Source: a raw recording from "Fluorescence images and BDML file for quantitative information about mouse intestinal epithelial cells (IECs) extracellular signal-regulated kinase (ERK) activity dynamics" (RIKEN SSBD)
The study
The collection images ERK activity in mouse small-intestinal epithelium, in a living mouse and in organoids, using the nuclear FRET sensor EKAREV-NLS, whose FRET/CFP ratio rises when ERK phosphorylates it. Organoid experiments pair a 5-frame baseline with a 30-frame run after adding TPA, EGF or a kinase inhibitor. Only part of the study is available.

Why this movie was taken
It is the baseline before EGF stimulation; nothing is added during it. A mouse small-intestinal organoid in Matrigel was EGF-starved for 24 h (Noggin/R-spondin medium). Left, grey: sensor brightness (CFP+FRET), showing nuclei. Middle: FRET/CFP ratio, blue (0.86, lower ERK activity) through cyan, green and yellow to red (1.35, higher), dimmed by brightness; this range is specific to this movie, so colours cannot be compared with other movies. Right: transmitted light. Two-photon imaging (840 nm), single optical plane, 0.707 µm/pixel, 5 frames 60 s apart, 0 to 4 min. Background subtracted, lightly smoothed, gamma 0.7, downsized; drift not corrected. CFP/FRET channel order is inferred. Colour outside nuclei does not report ERK.

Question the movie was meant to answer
Before EGF is added, what is the ERK sensor ratio in nuclei across the starved organoid, and does it change over four minutes?

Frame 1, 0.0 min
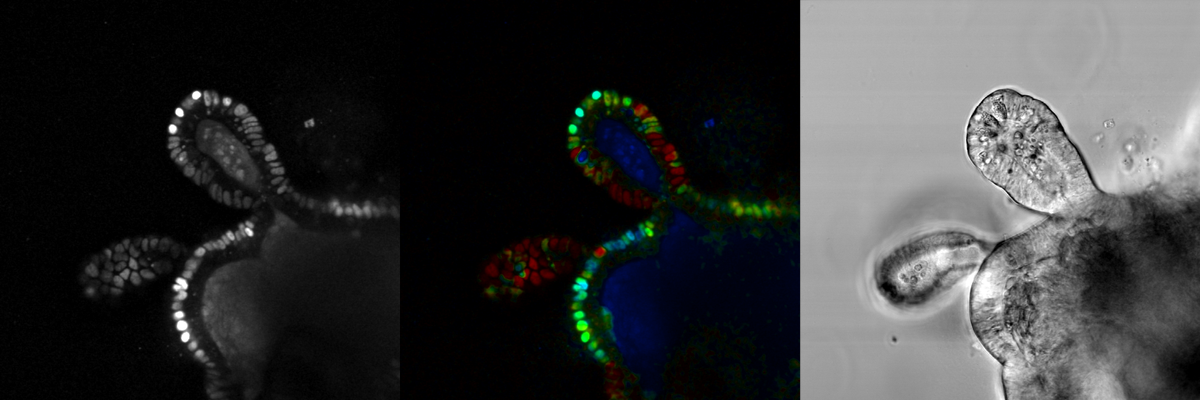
This mouse organoid is a closed intestinal epithelium: one layer of cells encloses a lumen, with crypt-like buds projecting from a central, more villus-like body. Buds normally house dividing stem and progenitor cells beside Paneth cells, while differentiated cells line the body and are shed inward. The coarse granules in cells near the upper bud's tip suggest Paneth cells. Nuclei line the basal side of that bud, facing the Matrigel, whereas the plane cuts the smaller bud's wall nearly face-on, giving a mosaic of nuclei.

EGF normally activates EGFR, which signals through Ras, Raf and MEK to ERK. EKAREV-NLS reports the nuclear balance between ERK and opposing phosphatases, and this baseline sets the reference for adding EGF.

After 24 h of starvation, the cells have not settled at one uniform ratio. Most nuclei in the smaller bud and along the upper bud's sides and neck read high, about a third of all nuclei at the ceiling of the displayed range (1.35). Those at its outer tip (about 1.1) and along much of the body wall read low to intermediate, lowest (about 0.95 to 1.0) on the stretch between the buds, where one cell stands out at about 1.33. The epithelium makes ErbB ligands of its own, including EGF and neuregulin from Paneth cells [PMC8327171], so self-made signals could contribute here. Several low-ratio nuclei are also the brightest, so sensor expression or cell type may explain part of the pattern. The signal in the lumen, probably shed cells and autofluorescence, does not report ERK.

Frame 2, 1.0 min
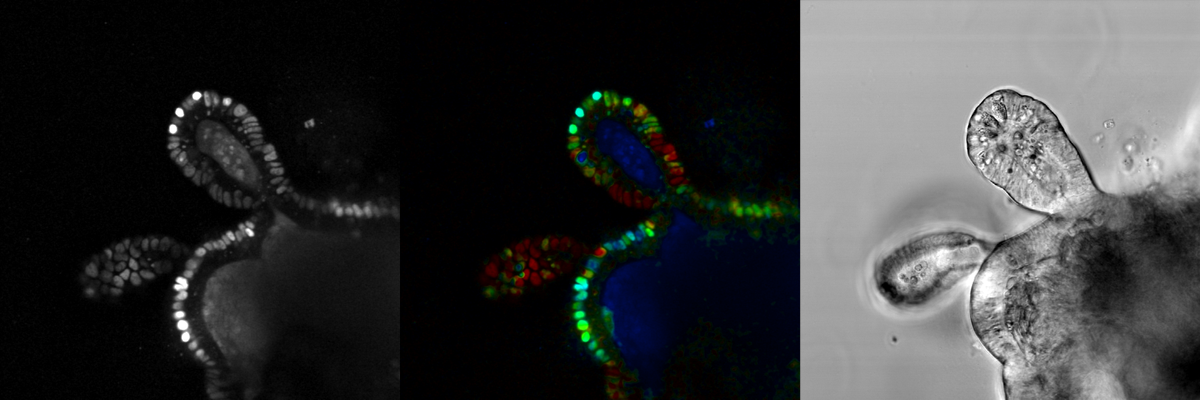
The epithelium keeps its uneven ERK pattern over this first minute. Nuclei at the upper bud's outer tip and along much of the body wall still read lower than most of those in the smaller bud and the upper bud's neck, so the differences between regions outlast a single frame.

Within that pattern, about a third of the nuclei on the upper bud's two flanks read slightly lower, mostly by 0.05 to 0.1, and hardly any read higher; the dim nuclei at the body wall's far end beyond the smaller bud dip too. The wall beyond the upper bud's neck is mixed, with no net change. Phosphatases could lower the sensor ratio this quickly if input from EGFR or ErbB2 dipped, but one interval cannot separate that from noise or a slight focus shift, which the subtly altered nuclear mosaic in the smaller bud hints at. Sensor brightness does not fall, so bleaching is an unlikely cause. I would not call it a fall in ERK activity yet.

The tissue itself is steady: the granule-filled, probable Paneth cells keep their granules and position, and the bud keeps its shape.

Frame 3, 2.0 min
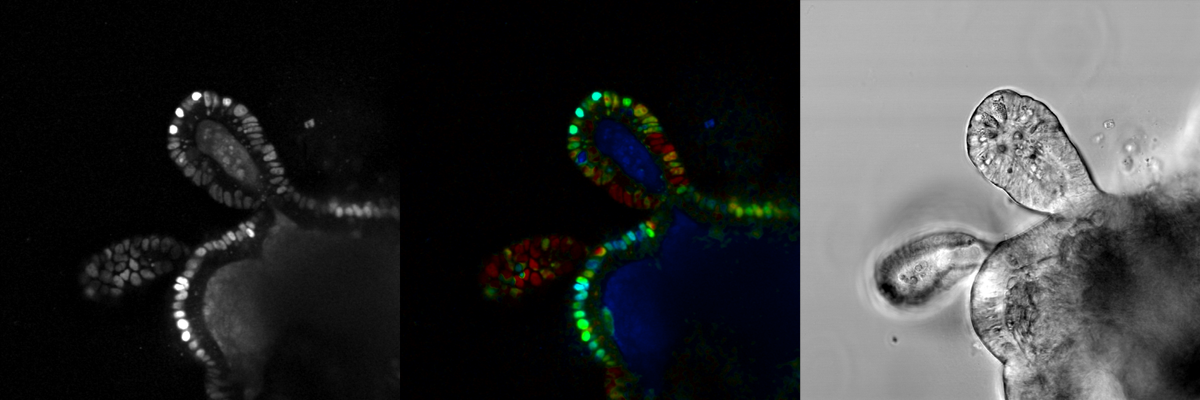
The starved epithelium is holding its regional ERK pattern rather than drifting together toward high or low activity, but one cell breaks from it. Nuclei in the smaller bud still read mostly high, while the upper bud's outer tip and the body wall below it stay low to intermediate. The lone high nucleus on the wall between the buds drops from about 1.32 to 1.27, while its neighbours stay low and its own brightness holds. The side facing the body's wall falls first; since free sensor should mix within a nucleus in seconds, that gradient suggests overlapping cells or a small focus shift add to whatever ERK is doing.

Other small changes are mixed. Some nuclei on the upper bud's flank nearest the body read a little lower. Along the body wall beyond the neck, a small patch reads slightly higher but the cells on either side read lower, for a slight net fall. Cell-by-cell shifts between MEK and phosphatase activity are possible, since ERK pulses are known in other epithelia, but noise or focus in these thin, crowded nuclei could do the same.

No tissue movement accompanies these shifts: the probable Paneth cells keep their granules, and the bud wall and neck hold their shape.

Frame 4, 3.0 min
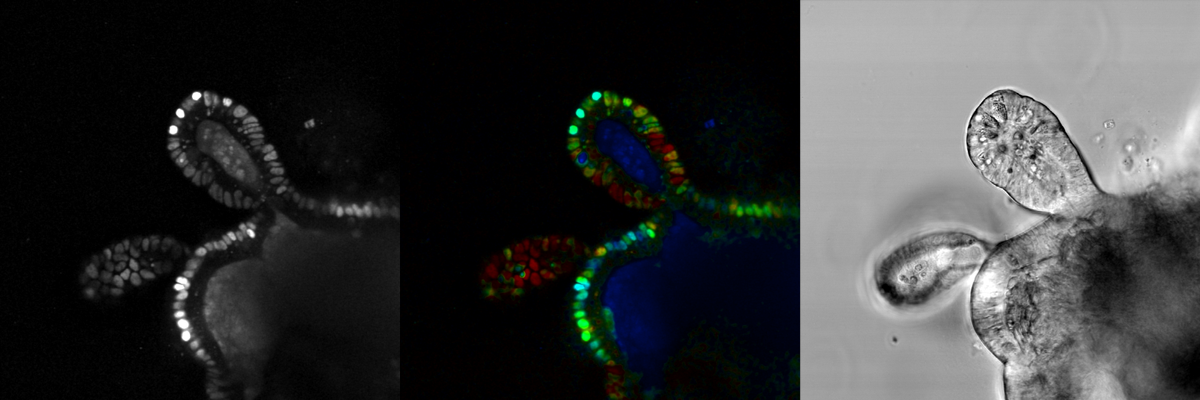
Most of the starved epithelium is holding steady, with nuclei broadly keeping their place in the ERK pattern. The same bright nuclei at the upper bud's outer tip and along the body wall still read low, while the upper bud's neck and the smaller bud remain mostly high. A few cells do change place: the lone high nucleus on the wall between the buds falls again, to about 1.22, and a previously lower nucleus on the smaller bud's edge rises from about 1.2 to 1.3, close to its high neighbours.

In HeLa cells, related sensors return to baseline when MEK is inhibited [PMC3926607]. If the high ratios do reflect ERK, those cells are therefore probably receiving continuing input, not carrying a leftover mark from before starvation. Three of the persistent low, bright nuclei at the tip lie at the basal ends of granule-filled cells, so some may belong to Paneth cells, but a fixed offset from strong sensor expression would look just as stable.

Along the body wall beyond the upper bud's neck, the average ratio slips a second time, by about 0.02. The nuclei there are also brightening slightly, which fits a slow focus change as well as falling ERK. The cells and their granules show no clear movement.

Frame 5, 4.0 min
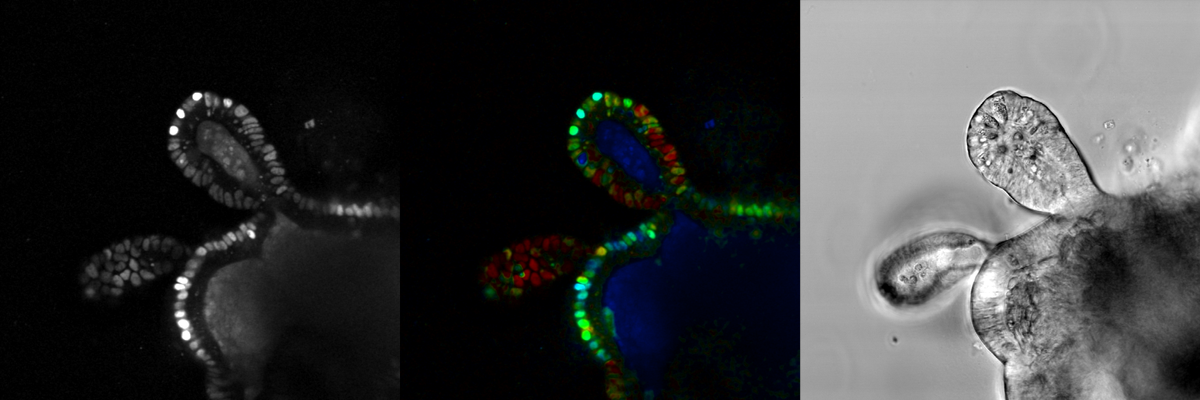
The starved epithelium ends its baseline with the same uneven ERK pattern: the smaller bud mostly high, and the brightest nuclei at the upper bud's outer tip and along the body wall low to intermediate. Several nuclei on the upper bud's outer flank, away from the smaller bud, now read higher, one of them back from about 1.21 to 1.31 after its slow dip. Some on the opposite side near the neck and at the far end of the body wall read slightly lower. These opposing shifts leave the average unchanged over this minute. The formerly high nucleus on the wall between the buds has stopped falling, at about 1.22, and still reads above its neighbours.

ERK pulses in breast epithelial cells last 20 to 30 min [PMC6387119], so four minutes could catch part of one without revealing it. The single wall nucleus could be the falling side of such a pulse, which this baseline is too short to confirm. The cells, their granules and the bud walls stay in place, so tissue rearrangement does not explain the pattern.

EGF can now test its cause: low nuclei that rise would have had spare ERK capacity, whereas little rise in high nuclei could mean strong existing input, a sensor near saturation, or simply the ceiling of this display.

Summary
The organoid is a closed intestinal epithelium with two crypt-like buds on a more villus-like body. EKAREV-NLS reports the nuclear balance between ERK, normally driven by EGFR through Ras, Raf and MEK, and opposing phosphatases. At 0 min, after 24 h without EGF, the cells already differ in ratio. It is mostly high in the smaller bud, the upper bud's neck and parts of its flanks, and low to intermediate at the upper bud's outer tip and along much of the body wall, lowest between the buds. At 1 min several flank nuclei read slightly lower. At 2 and 3 min small rises and falls are mixed, and by 4 min some nuclei on the upper bud's outer flank have recovered while others near the neck read lower. One high nucleus on the wall between the buds falls between 1 and 3 min and stays down. Bud shape and the granules of probable Paneth cells hold throughout. Local ErbB2 or EGFR input might sustain the high cells, but the movie does not test this.

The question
Largely answered for this plane. Ratios estimated from the display are about 1.3 or more in most of the smaller bud, about 1.1 at the upper bud's tip, and about 0.95 to 1.1 along most of the wall between and below the buds, and high again in dim nuclei at that wall's far end. From 0 to 4 min nuclei broadly keep their rank, and the mean over 86 nuclei goes only from about 1.22 to 1.20, mostly in the first two minutes. More than a third of nuclei touch the display ceiling of 1.35 at some point, so higher values and changes among them are hidden. Sensor brightness does not fall, so bleaching is not evident, but a slow focus change could explain a drift this small. The movie cannot show how much of the ratio is ERK, and one plane misses most cells.

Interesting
1. The lone high nucleus on the wall between the buds falls from about 1.33 to 1.22 at steady brightness, while its close neighbours stay low. It could be the end of an ERK pulse. However, its two halves change out of step, which freely mixing sensor should not do, so an overlapping cell or focus is possible. Longer three-dimensional imaging would tell.

2. Across the organoid, bright nuclei tend to read lower than dim ones. The trend is absent within the smaller bud and along the body wall, and there was no clear overall trend in a TPA-treated organoid or at the start of an untreated baseline. Regional or cell-type differences therefore seem likelier than a general sensor artefact. At the bud tip, where the brightest nuclei sit under granule-filled cells, both remain possible. A MEK inhibitor and a phosphorylation-dead sensor would test it.

3. A very low-ratio body persists on the upper bud's flank facing the smaller bud. It is about as large as a nucleus, brighter than most of its neighbours and holds an intense point. Its ratio, about 0.9, resembles the lumen and outside debris, so autofluorescent granules or a dying cell are at least as likely as a cell with little ERK activity. A z-stack, lysozyme staining and a sensor-free organoid would tell.

4. In the smaller bud, some lower-ratio nuclei sit among high neighbours, and one at its edge rises from about 1.2 to 1.35. Crypt cells may set ERK individually. Confidence is low, because these nuclei are dim, crowded and noisy. Longer imaging, then phospho-ERK, Lgr5 and lysozyme staining of the same cells, would test it.

